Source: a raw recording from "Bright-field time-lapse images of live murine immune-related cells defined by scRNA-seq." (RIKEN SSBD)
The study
The depositors filmed single live mouse cells in bright field, then isolated each with an automated cell picker and profiled it by single-cell RNA sequencing, which gave its type. One set covers three cell lines (T cell, leukemia, hematopoietic progenitor); the other covers primary peripheral blood mononuclear cells (CD4+ T, CD8+ T and B cells).

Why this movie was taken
It is one of many recordings in the blood-cell set, pairing a live cell's appearance over time with its sequencing-based type; the wider aim is not stated. This cell was typed as a primary B cell. No treatment, stimulus or control is recorded; medium, temperature and substrate are unknown. Imaging is label-free greyscale transmitted light (Nikon Ti2-E, inverted, 20x), one focal plane; brightness is optical contrast and depends on focus, not a reporter. There are 30 frames, 1 min apart, 0 to 29 min. The 32 x 32 µm crop was enlarged 4x to 400 x 400 pixels (0.08 µm per pixel), so fine detail is limited. It appears to be re-centred on the cell in each frame (inferred), so travel cannot be measured. Any other cell in view is of unknown type.

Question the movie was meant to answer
What do the shape, outline and internal bright-field texture of this B cell look like over 29 min, and do they change?

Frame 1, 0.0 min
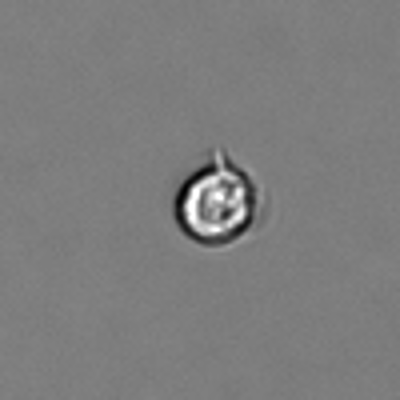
A resting B cell is a small sphere mostly filled by its nucleus, with a thin rim of cytoplasm holding a few mitochondria and other organelles. Beneath the membrane, a cortex of actin and myosin, tied to the membrane by ezrin-family linkers, keeps the cell round under tension. In blood B cells generally, this surface carries short actin-cored microvilli, which help the cell touch vessel walls and sample antigen through its receptors. The recording asks whether this cell's outline and internal texture hold steady or change over 29 min; no stimulus is recorded, so any change would be spontaneous or a response to unknown culture conditions.

At the start the B cell is compact and nearly round, about 6.5 µm across, as expected for an unactivated lymphocyte, with an unbroken edge that argues against gross lysis. It has no clear front or trailing uropod, so it does not look polarized for crawling. One thin projection, roughly 1.5 µm long, stands out from its surface; it is probably a microvillus or short filopodium, though a membrane tether or retraction fibre would look similar. A faint thin arc also lies about 1 µm outside the edge on one flank. It is one-sided and stands apart from the narrow halo that hugs the cell, so it is more likely a thin lamellipodium or shallow bleb, partly out of focus, than diffraction. The patchy interior probably reflects clumped chromatin and organelles, but the bright-field contrast depends on focus and cannot separate them.

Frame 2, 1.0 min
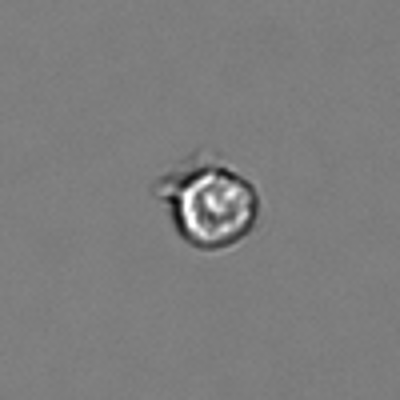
The B cell's surface is active even though its body stays round: within a minute the thin projection is gone from its first site, and a shorter-looking, broader one, about 1.5 µm long, stands roughly a quarter-turn or less around the edge. Only a faint, blurred trace remains near the old site. One reading is turnover, with actin disassembling in the first protrusion while polymerization pushes out another, which is fast enough to happen within a minute in lymphocytes. The other is that a loosely attached cell rolled or its projection swung, carrying the same structure to a new position and partly out of focus. One-minute sampling cannot separate these.

The interior has also been rearranged, which fits rotation of the nucleus or whole cell, but its patches do not clearly turn together with the projection, and a focus shift could contribute. Body diameter is nearly unchanged and no front or uropod has formed, so the cell is not spreading or polarizing.

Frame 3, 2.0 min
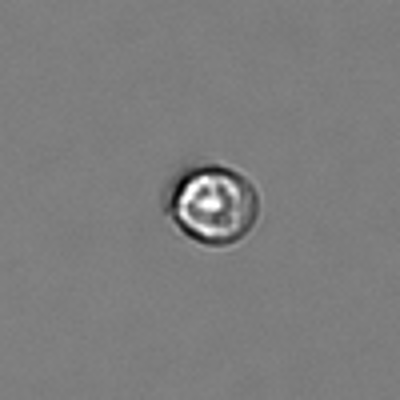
The B cell has lost most of its side projection and now shows a one-sided layout: a smooth, pale crescent about 1 µm wide lies between the textured interior and the cell edge, opposite where the projection stood. The crescent is probably organelle-poor cytoplasm beside an off-centre nucleus. Either the nucleus and organelles shifted within the cell, or the whole cell rolled and brought its cytoplasm-rich side into profile. A broad, shallow bleb, where membrane lifts off the cortex and fills with cytosol, is also possible, but overall width has barely changed, so there is little sign of net outward bulging.

Only a small nub remains near the projection's last site. Actin disassembly and retraction would explain this, as would rolling that carried the projection out of focus. The central bright and dark patches best match those at 1 min after a turn of about 50°, and the nub has moved roughly 30° the same way, so some turning of the cell probably contributed, although focus may also have changed. The crescent alone does not show a crawling front, and no uropod has formed.

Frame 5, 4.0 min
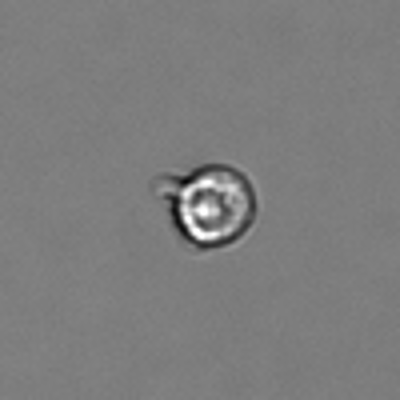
The B cell has rebuilt a protrusion on the side that carried the nub, and it has changed form quickly. By 3 min a thin process about 2 µm long extended from a slightly tapered shoulder, with a faint thin crescent about 1 µm out along the neighbouring edge. By 4 min that crescent is gone, and a pale, broader extension, about 2 µm long and 1.5 µm wide, stands at the process's site with a faint rounded end. Actin polymerization could have widened a filopodium-like process into a small lamellipodium or ruffle. Local membrane detachment could instead have made a cytosol-filled bleb. A sheet turning from edge-on to face-on, partly out of focus, would also look like this.

Activity has stayed near one side since 1 min, so free tumbling now seems less likely as the whole explanation, though some rolling remains possible. The pale crescent inside the cell was gone by 3 min, which weakens the idea of a stable cytoplasm-rich pole. The body stays round and similar in width, suggesting the cortex still holds its shape. This side could be an early front or a rear tail, but with the cell re-centred, its direction of travel is unknown.

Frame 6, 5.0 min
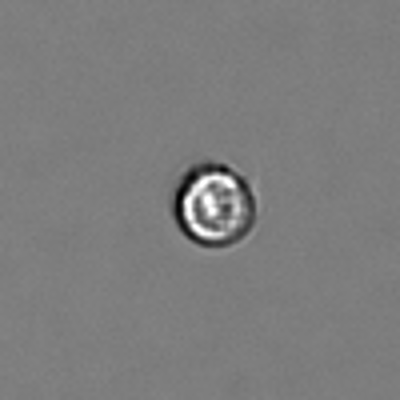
The B cell has returned to an almost smooth sphere: the 2 µm extension seen at 4 min is gone from its profile, leaving no stalk at its base. If the cell withdrew it, retraction averaged at least about 2 µm per minute. Actin disassembly with myosin pulling could collapse a small lamellipodium or ruffle this fast. In other cells, blebs are also retracted in about a minute or two, once a new actomyosin cortex assembles beneath the lifted membrane (PMC4632591). Turning also contributed: the interior matches its 4 min pattern best after a turn of about an eighth of the circle, much better than chance. A turn in the plane would have carried the extension round the edge rather than hidden it, so the cell either withdrew it or also tilted it out of view.

Only slight unevenness remains along the edge, about where that turn would have brought the extension's base, perhaps short surface folds or microvilli. Body width stays near 6.5 µm, so the cell is not spreading. Losing the extension weakens the earlier suggestion of an early front or rear tail; brief, repeated protrusion without lasting polarity now fits better.

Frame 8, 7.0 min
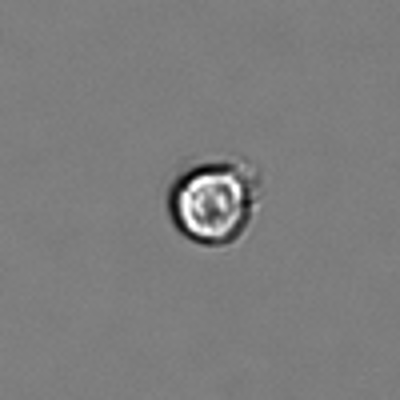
The B cell is protruding again, and its active patch has either moved or been joined by a new one. By 6 min a pale nub about 1 µm long rose from the rough stretch of edge left at 5 min. By 7 min that spot was smooth, and an irregular extension about 2.5 µm wide, reaching roughly 1 µm out, stood about a sixth of a turn around the edge, with a smaller process farther along.

Two processes at once suggest that local actin assembly is building a small ruffle and a filopodium- or microvillus-like process while the nub retracts. A cluster of small blebs could look similar. Rolling could instead have carried the nub around and brought other processes into view; the changed interior allows this but does not prove it.

This shift weakens my 4 min argument that activity staying on one side made tumbling less likely. The body is slightly flattened near the protrusions but has not widened, so there is still no clear spreading or lasting polarity.

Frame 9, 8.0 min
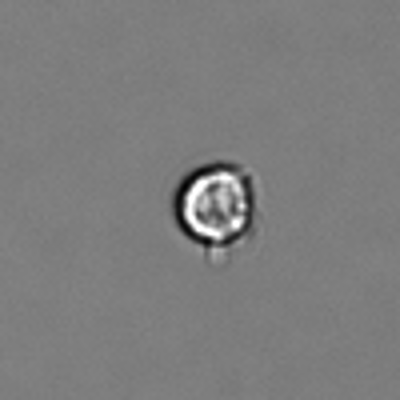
The B cell has put out a new protrusion at a third site while dismantling the earlier pair. A pale, smooth extension about 1.5 µm long and wide now stands on an edge that was smooth at 7 min, roughly three-eighths of a turn from the ruffle-like extension. That ruffle has shrunk to a small break in the edge, and the process beside it is gone, leaving this side somewhat flattened.

Local actin polymerization could have built a small lamellipodium. Pressure could instead have lifted membrane off a weakened patch of cortex into a bleb, which the smooth form allows. Two paired pale patches around a darker centre persist inside with a similar orientation, so a large in-plane turn carrying the old protrusion here seems unlikely; tilting could still have brought this one into view.

Bright spots now lie near the flattened edge, possibly vesicles or focus-dependent folds. Body width remains near 6.5 µm, so protrusion sites are changing without spreading or stable polarity.

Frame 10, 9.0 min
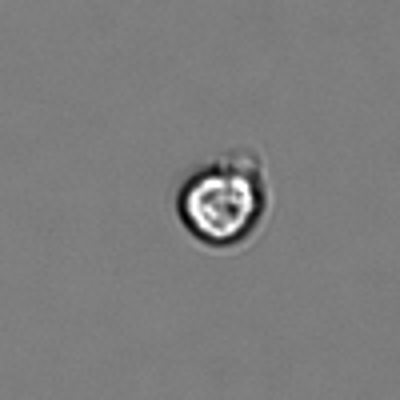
The B cell has switched its main protrusion to almost the opposite side. The extension seen at 8 min is gone, its site is smooth, and a larger, two-part structure about 4 µm wide now reaches about 1.5 µm from an area including the earlier break in the edge. The reactivated site suggests a ruffle regrew there rather than shutting down for good, with branched actin probably pushing out folded membrane. The larger lobe's rounded, faint outline also fits a bleb, and the narrow part beside it could be a microvillus-like process or another fold.

The bright rim is notched beneath the protrusion, perhaps where the cortex is folded or contracting, though overlapping membrane could produce the same contrast. The interior no longer keeps its paired pale patches, so rolling or tilting is again plausible; a stronger outer halo suggests focus also changed. The opposite side tapers slightly, but one frame of asymmetry does not establish a front and uropod, and the compact body shows no clear spreading.

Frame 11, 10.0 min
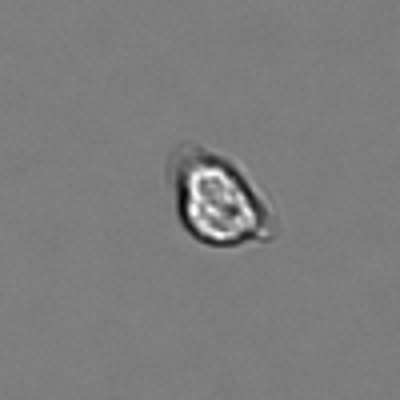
The B cell has elongated for the first time, changing from a near-sphere to a wedge about 8.5 µm long and 6 µm wide. The interior's dark patch and neighbouring bright streak keep their places, so this looks like real deformation rather than a rolled view. Longer in one direction and slightly narrower across, the cell has probably redistributed its contents as the cortex relaxed at the ends or contracted along the sides.

The two-part protrusion from 9 min is gone, leaving a straightened flank. A faint, broad extension now stands at one end, and a small bright knob, about 1 µm across, at the tapered other end. These could be a lamellipodium or bleb at a front and a uropod tip or retraction fibre behind, giving the strongest hint of polarity so far. Two opposing protrusions, or adhesion stretching the cell, would look similar, and travel cannot be checked. My 4 min view that the cortex holds the body round no longer applies.

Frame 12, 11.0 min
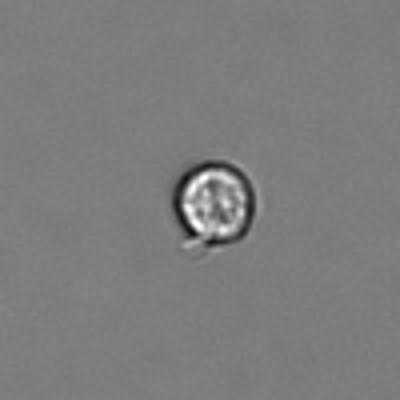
The B cell has rounded up again within a minute, going from the 8.5 µm wedge to a near-sphere about 6.5 to 7 µm across. The actomyosin cortex probably regained even tension and pulled both ends in, perhaps helped by release of an attachment. The short axis has widened only from about 6 to 6.6 µm, which favours real rounding, but the gain is small enough that an end-on view of the same wedge cannot be excluded.

The extension and opposite knob are gone from their sites, so the front-and-rear layout suggested at 10 min was transient at most. A narrow process about 1.5 µm long now leaves the cell roughly a quarter-turn from the knob, with a faint rounded lobe beside it. The bright rim is broken at their base, which could be a bleb neck open to the cytoplasm, or membrane folds of a small ruffle overlapping the edge. The knob could instead have been carried here by rolling, since the interior has also rearranged.

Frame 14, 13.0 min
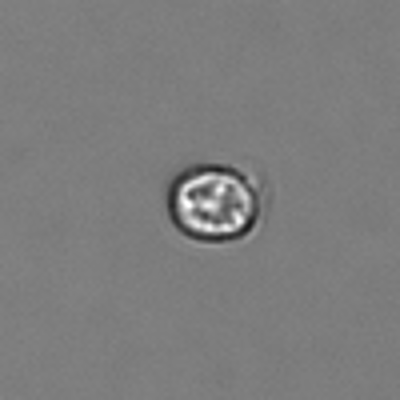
The B cell passed through its most widespread surface remodelling so far, then smoothed over again within a minute. At 12 min the process from 11 min had become a broader, irregular cluster beside a flattened flank, and the bright-field rim was also broken at the base and on the opposite shoulder. Actin-driven ruffling at several sites, with the cortex contracting along the flat flank, would explain this. Several small blebs over a locally weakened cortex, or folds of the upper surface passing through focus, could look similar.

By 13 min the cluster is gone and the rim is continuous, so the disruption was reversible and not progressive damage. The body is now a mild oval, about 7.3 by 6.3 µm, without the 10 min wedge's tapered end. A faint, thin extension lies near the shoulder that was broken at 12 min, probably a lamellipodium or shallow bleb growing there. It lies roughly opposite the lost cluster, but rolling remains possible because the interior has rearranged again.

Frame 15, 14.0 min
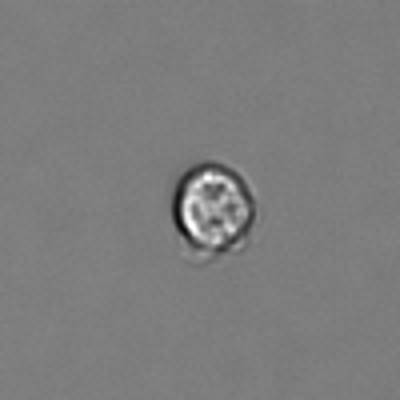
The B cell has shifted its protrusive activity to another stretch of surface and changed the direction of its oval. The thin extension seen at 13 min is gone, leaving a straightened flank. About a third of a turn away, a faint rounded lobe roughly 3 µm wide now reaches about 1 µm out, with a smaller lobe beside it. Their smooth, arc-like outlines and lack of internal texture fit organelle-free blebs, filled as cortical tension drives cytosol under detached membrane, but thin actin-built lamellipodia would look much the same.

The body keeps nearly the same proportions, about 7.1 by 6.6 µm, with its long axis turned by roughly a quarter-turn. Cortical contraction along a new axis could do this. So could a whole-cell turn, which would also carry the old extension toward the new lobes. The interior, now four dark patches around a paler centre, probably clumped chromatin, does not match a simple in-plane turn, so tilting or internal rearrangement would also be needed.

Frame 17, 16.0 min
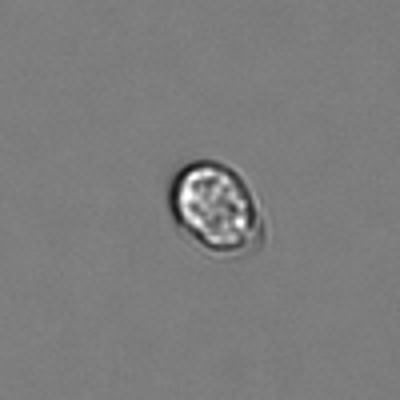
The B cell first pulled itself round, then pushed part of its body out on one side. By 15 min it was a near-sphere about 6.5 µm across, as expected if the cortex regained even tension and drew membrane in. It also turned: the interior matches its 14 min pattern best after a turn of about 25°, clearly better than chance. The small, irregular process left at 15 min lies close to where that turn would bring the broad lobe, and a faint arc beside it close to where it would bring the smaller one, so both may be the old lobes, shrunken and carried round. By 16 min the cell is about 8 by 6 µm, with a blunt, textured bulge near that process.

Several dark patches and a bright spot appear to keep similar relative positions from 15 to 16 min, which favours real deformation over rolling, though the match is modest. Cortical contraction, perhaps at the slightly indented flank, probably drives cytoplasm and organelles into a weaker region. A pale crescent reaches about 1 µm beyond a break in the rim, which fits a bleb open to the cytoplasm, or a thin lamellipodium overlapping the edge.

Activity has remained in roughly one sector since 14 min, suggesting brief polarity, but without travel it could be front or rear.

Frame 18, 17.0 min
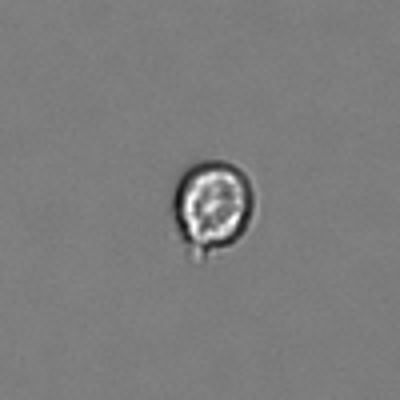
The B cell has pulled its blunt bulge back in and traded the broad crescent for a narrow process. The body is again a smooth oval, about 7 by 6.2 µm, and the indented flank has filled out. This suggests that the local contraction relaxed or cortical tension evened out, letting displaced cytoplasm flow back. The crescent's former site now has a continuous rim.

The new process is about 1.4 µm long and just under 1 µm wide. It stands roughly a fifth of a turn from the crescent, near the junction of the former bulge and indented flank. Bundled actin could support it as a stubby filopodium, or it could be a small ruffle seen edge-on or a retraction fibre left as the bulge withdrew. The rim opens at its base, so a narrow bleb filled with cytoplasm also fits.

The interior, now with a central pale streak between darker patches, has rearranged enough that rolling may contribute. Losing the bulge weakens the brief polarity suggested at 16 min.

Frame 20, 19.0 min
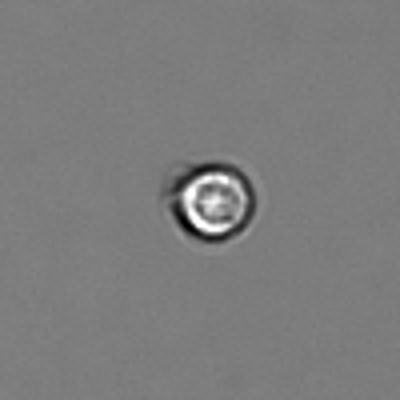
The B cell briefly became slightly lopsided, then its cortex drew it back to a near-sphere while protrusion continued at one small site. At 18 min the body was a blunt wedge, about 7.3 by 6.5 µm, with one straightened flank. Its narrow corner carried a small knob and a faint, thin lobe reaching a little over 1 µm out. Contraction along that flank, with a lamellipodium or shallow bleb at the corner, would explain this. By 19 min the body is about 6.5 µm across, with a short spike and a faint lobe at a slightly pointed edge, perhaps a filopodium beside a ruffle or a membrane tether.

The protruding site has moved the same way around the edge in two steps, nearly a quarter-turn since 17 min. In the first step the oval's long axis turned in the same direction by a similar 15 to 30°, so a small turn of the whole cell is the simplest account. In the second the interior shows no matching turn, so a new site of actin assembly, activity travelling along the cortex, or tilting is as likely.

The patchy centre, about 4 µm wide, lies inside a bright ring that has kept nearly the same radius from the start, so the ring is better read as an optical effect of the cell's edge than as the nuclear border; the stronger halo suggests focus also changed.

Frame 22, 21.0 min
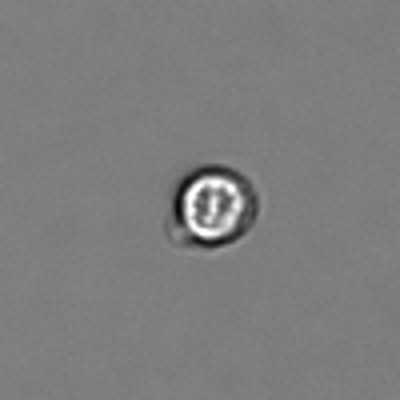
The B cell has concentrated its protrusion into one lobe, then broadened that lobe while the rest of its active edge quieted. By 20 min a pale process about 2 µm long stood roughly a tenth of a turn from the 19 min spike, with small irregular processes between. By 21 min those were gone, and the process had become a fainter, rounded lobe nearly 3 µm wide, reaching only about 1.3 µm out from nearly the same site.

Its thin outline, clear inside and open rim at the base fit a bleb whose neck widened as more membrane peeled from the cortex. Branched actin fanning a narrow process into a lamellipodium would look similar. Because the site held while the interior rearranged, a simple in-plane turn cannot explain the latest change.

On nearly the opposite side, the rim has become a broader, textured band, perhaps folded membrane or thin cytoplasm above or below the main focus. The body remains about 6.6 µm across, so two altered sides do not yet show a front and rear.

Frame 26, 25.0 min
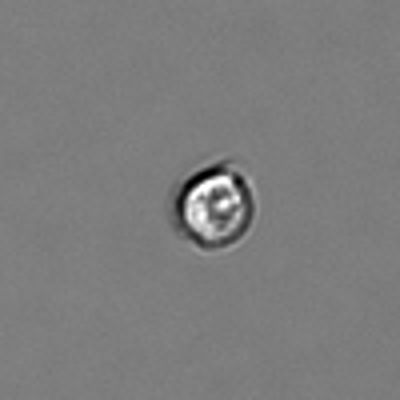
The B cell has run through two quick rounds of pushing out and rounding up, at different parts of its surface. By 22 min the 21 min lobe was gone and the body had stretched to about 7.2 by 6.3 µm, with a bright-filled bulge roughly a tenth of a turn away. The paired dark patches kept their places, so cortical contraction probably squeezed cytoplasm into a weaker spot. By 23 min the body was round again, about 6.5 µm across, but not bare: a faint, thin arc lay about 1 µm outside one flank, probably a low lamellipodium or shallow bleb partly out of focus.

Within the next minute that arc had gone and, on nearly the opposite side, the cell raised its broadest protrusion yet: two rounded lobes, the larger about 2 µm wide, joined by a faint arc along nearly 6 µm of slightly flattened edge. Neighbouring blebs, or the upturned ends of one actin-built ruffle, would fit. It stood on the side that was banded at 21 min, though rolling may have carried other membrane there.

By 25 min the lobes have gone. A straight flank now ends in a corner with an open rim and a thin process, perhaps a small lamellipodium or bleb neck. Such rapid recovery suggests a working cortex, still without stable polarity.

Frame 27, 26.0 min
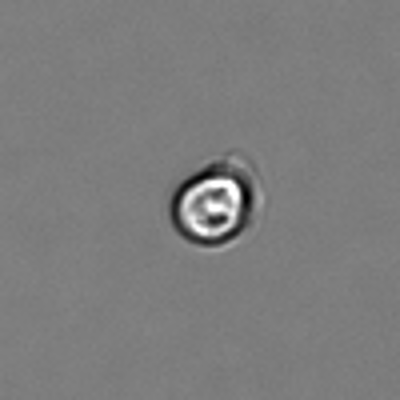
The B cell has widened the small process at its corner into a thin, continuous crescent that wraps about 6 µm of its edge and reaches just over 1 µm out. Branched actin fanning sideways from the corner could build such a sheet, so a lamellipodium or ruffle fits well. A bleb whose membrane peeled progressively off the cortex would look similar, and the gap in the rim at 25 min could have been its early neck. The rim now runs unbroken beneath the crescent, as it would around a cell body with a sheet beside it, or along a cortex left behind under a bleb.

Two dark internal patches either side of a bright centre keep roughly their orientation, so a large in-plane turn is unlikely and the corner probably did grow. The opposite side has become smooth and rounded, giving a one-sided layout without a tail. The heavier, more even rim suggests a focus change, but a one-sided crescent is hard to explain by focus alone. The body stays near 6.5 µm, so this is local protrusion, not whole-cell spreading.

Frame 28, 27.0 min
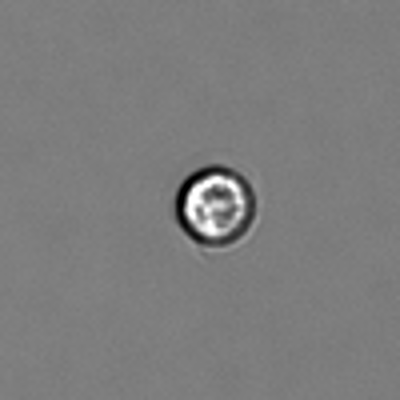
The B cell has withdrawn its crescent and rounded up, losing the one-sided layout of 26 min. A sheet about 6 µm long vanished within a minute. If it was a lamellipodium, its branched actin probably disassembled while membrane and cortex were drawn back. If it was a bleb, a new actomyosin cortex could have pulled it in. The corner has gone too, and the cell is now nearly circular, about 6.5 µm across with a continuous rim, which fits evenly restored cortical tension.

Nearly opposite the lost crescent, a very thin, faint process now leaves the edge at a tangent, reaching roughly 1 µm out. It could be a filopodium, a fold seen edge-on, or a membrane tether or retraction fibre. Dark patches still flank a bright centre in much the same orientation, so a half-turn in the plane probably did not carry the crescent there, though tilting could hide it. This favours another brief protrusion cycle over lasting polarity.

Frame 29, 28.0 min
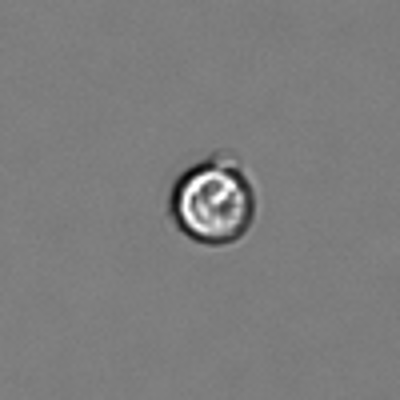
The B cell has begun another protrusion cycle, raising a pale, rounded lobe from an edge that was smooth a minute ago. The lobe is about 2.4 µm wide, reaches just over 1 µm out, and stands nearly opposite the thin process of 27 min, which has gone. The bright-field rim is notched open at its base, so a bleb is a good fit: membrane lifting from a weak patch of cortex and filling with cytosol through a neck. A small actin-built ruffle folded over the edge could also interrupt the rim.

The profile had no comparable lobe at 27 min, so an in-plane turn alone cannot explain it, but tilting could have brought it into view. The dark patches and bright streak inside now lie obliquely, without all turning together, which leaves tilting or internal rearrangement possible.

A slight roughness about an eighth of a turn from the lost process may be its remnant or a new fold. The body stays near 6.5 µm and round, so protrusion remains local, without spreading or an established front.

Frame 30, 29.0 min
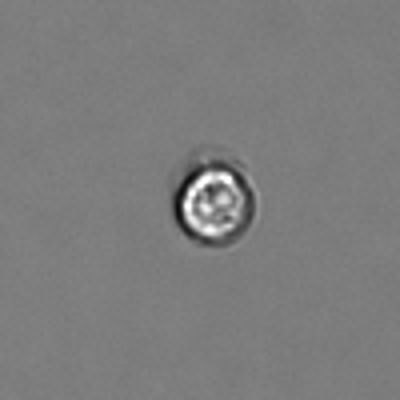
The B cell ends the recording by widening its latest protrusion in place. The 28 min lobe has become a fainter arc spanning about 4.5 µm of edge, still reaching little more than 1 µm out, with a small bright spot and a short dark streak near its two ends. Branched actin fanning sideways would build such a thin sheet, and the spot and streak could be folds in a ruffle. The rim has closed beneath it, which weakens the open-necked bleb suggested at 28 min, although membrane peeling more widely off an intact cortex would also fit.

Inside the bright optical ring, which has been present throughout, the oblique bright streak has broken up into several smaller patches. Tilting, internal rearrangement or a focus change could all contribute, and the nucleus cannot be picked out from this.

Over 29 min, the cell repeatedly protruded, deformed and rounded up at roughly 6 to 7 µm across. This fits a live, working cortex without lasting polarity, clear spreading or gross lysis. Bright field alone cannot settle bleb versus lamellipodium, or how much the cell rolled.

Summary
A B cell's shape depends on the balance between an actomyosin cortex, which pulls it round, and local actin assembly or membrane detachment, which pushes protrusions out. This cell repeatedly tipped that balance and restored it. At 0 min it was a compact sphere about 6.5 µm across with one thin process and a faint arc along one flank. It then made narrow processes, irregular ruffle-like clusters (7, 12 min) and thin rounded lobes or crescents (4, 21, 23, 24, 26, 29 min). Most reached 1 to 2 µm out and were lost or reshaped within a minute or two, at changing sites.

The whole body sometimes deformed too, into a wedge about 8.5 µm long at 10 min and a bulged form at 16 min, probably through uneven cortical contraction. It was nearly round again at 11 min and a smooth oval at 17 min. The cell also turned at times: the interior shifted round by about an eighth of a turn between 4 and 5 min and by about 25° between 14 and 15 min. At 29 min it was still compact, with a thin arc outside a continuous edge. It showed no gross lysis, sustained spreading or lasting front and rear.

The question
The movie answers this partly. The B cell is a compact sphere to mild oval, usually 6 to 7 µm across, and its outline clearly changes: compare the single process at 0 min, the irregular cluster at 7 min, the smooth oval at 13 min, the lobe at 21 min and the thin arc at 29 min. The wedge at 10 min and recovery at 11 min show that the body also deforms.

Its patchy interior changes as well, from paired dark patches around a bright streak at 21 min to several smaller patches at 29 min, always inside a bright ring that is probably optical. Chromatin, organelles, rolling and focus cannot be separated here. One cell cannot show what is typical of B cells, and other B cells in the same dataset differ: two stay nearly round for 29 min while their interior texture still changes from minute to minute, and one repeatedly elongates and rounds up as this one does. Changing texture therefore does not depend on protrusion.

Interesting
1. The protrusions turn over within about one to two minutes. They could be blebs, lamellipodia or both, perhaps probing the surroundings or responding to handling stress. I am confident of the turnover in profile, but unsure of the mechanism. Imaging labelled actin and membrane every few seconds would test it. Myosin II inhibitors would help, but Arp2/3 inhibition alone could mislead, because partial loss of Arp2/3 itself triggers blebbing in T cells (PMC7028084).

2. The elongated forms at 10 and 16 min could be failed attempts to polarize. Preserved internal landmarks make real deformation likely at 10 min and plausible at 16 min, but polarity is a guess, since adhesion could also stretch the cell. Uncropped tracks, labelled myosin and ezrin, and added chemokine would test whether these shapes lead to crawling.

3. The protruding site shifted the same way around the edge in two steps from 17 to 19 min. In the first step the body's long axis turned with it, so a small turn of the whole cell is the simplest reading; the second has no matching turn inside and could be a new site or actin activity travelling along the cortex. My confidence is low, because the sequence is short. Fast three-dimensional imaging of labelled actin and DNA would separate these.

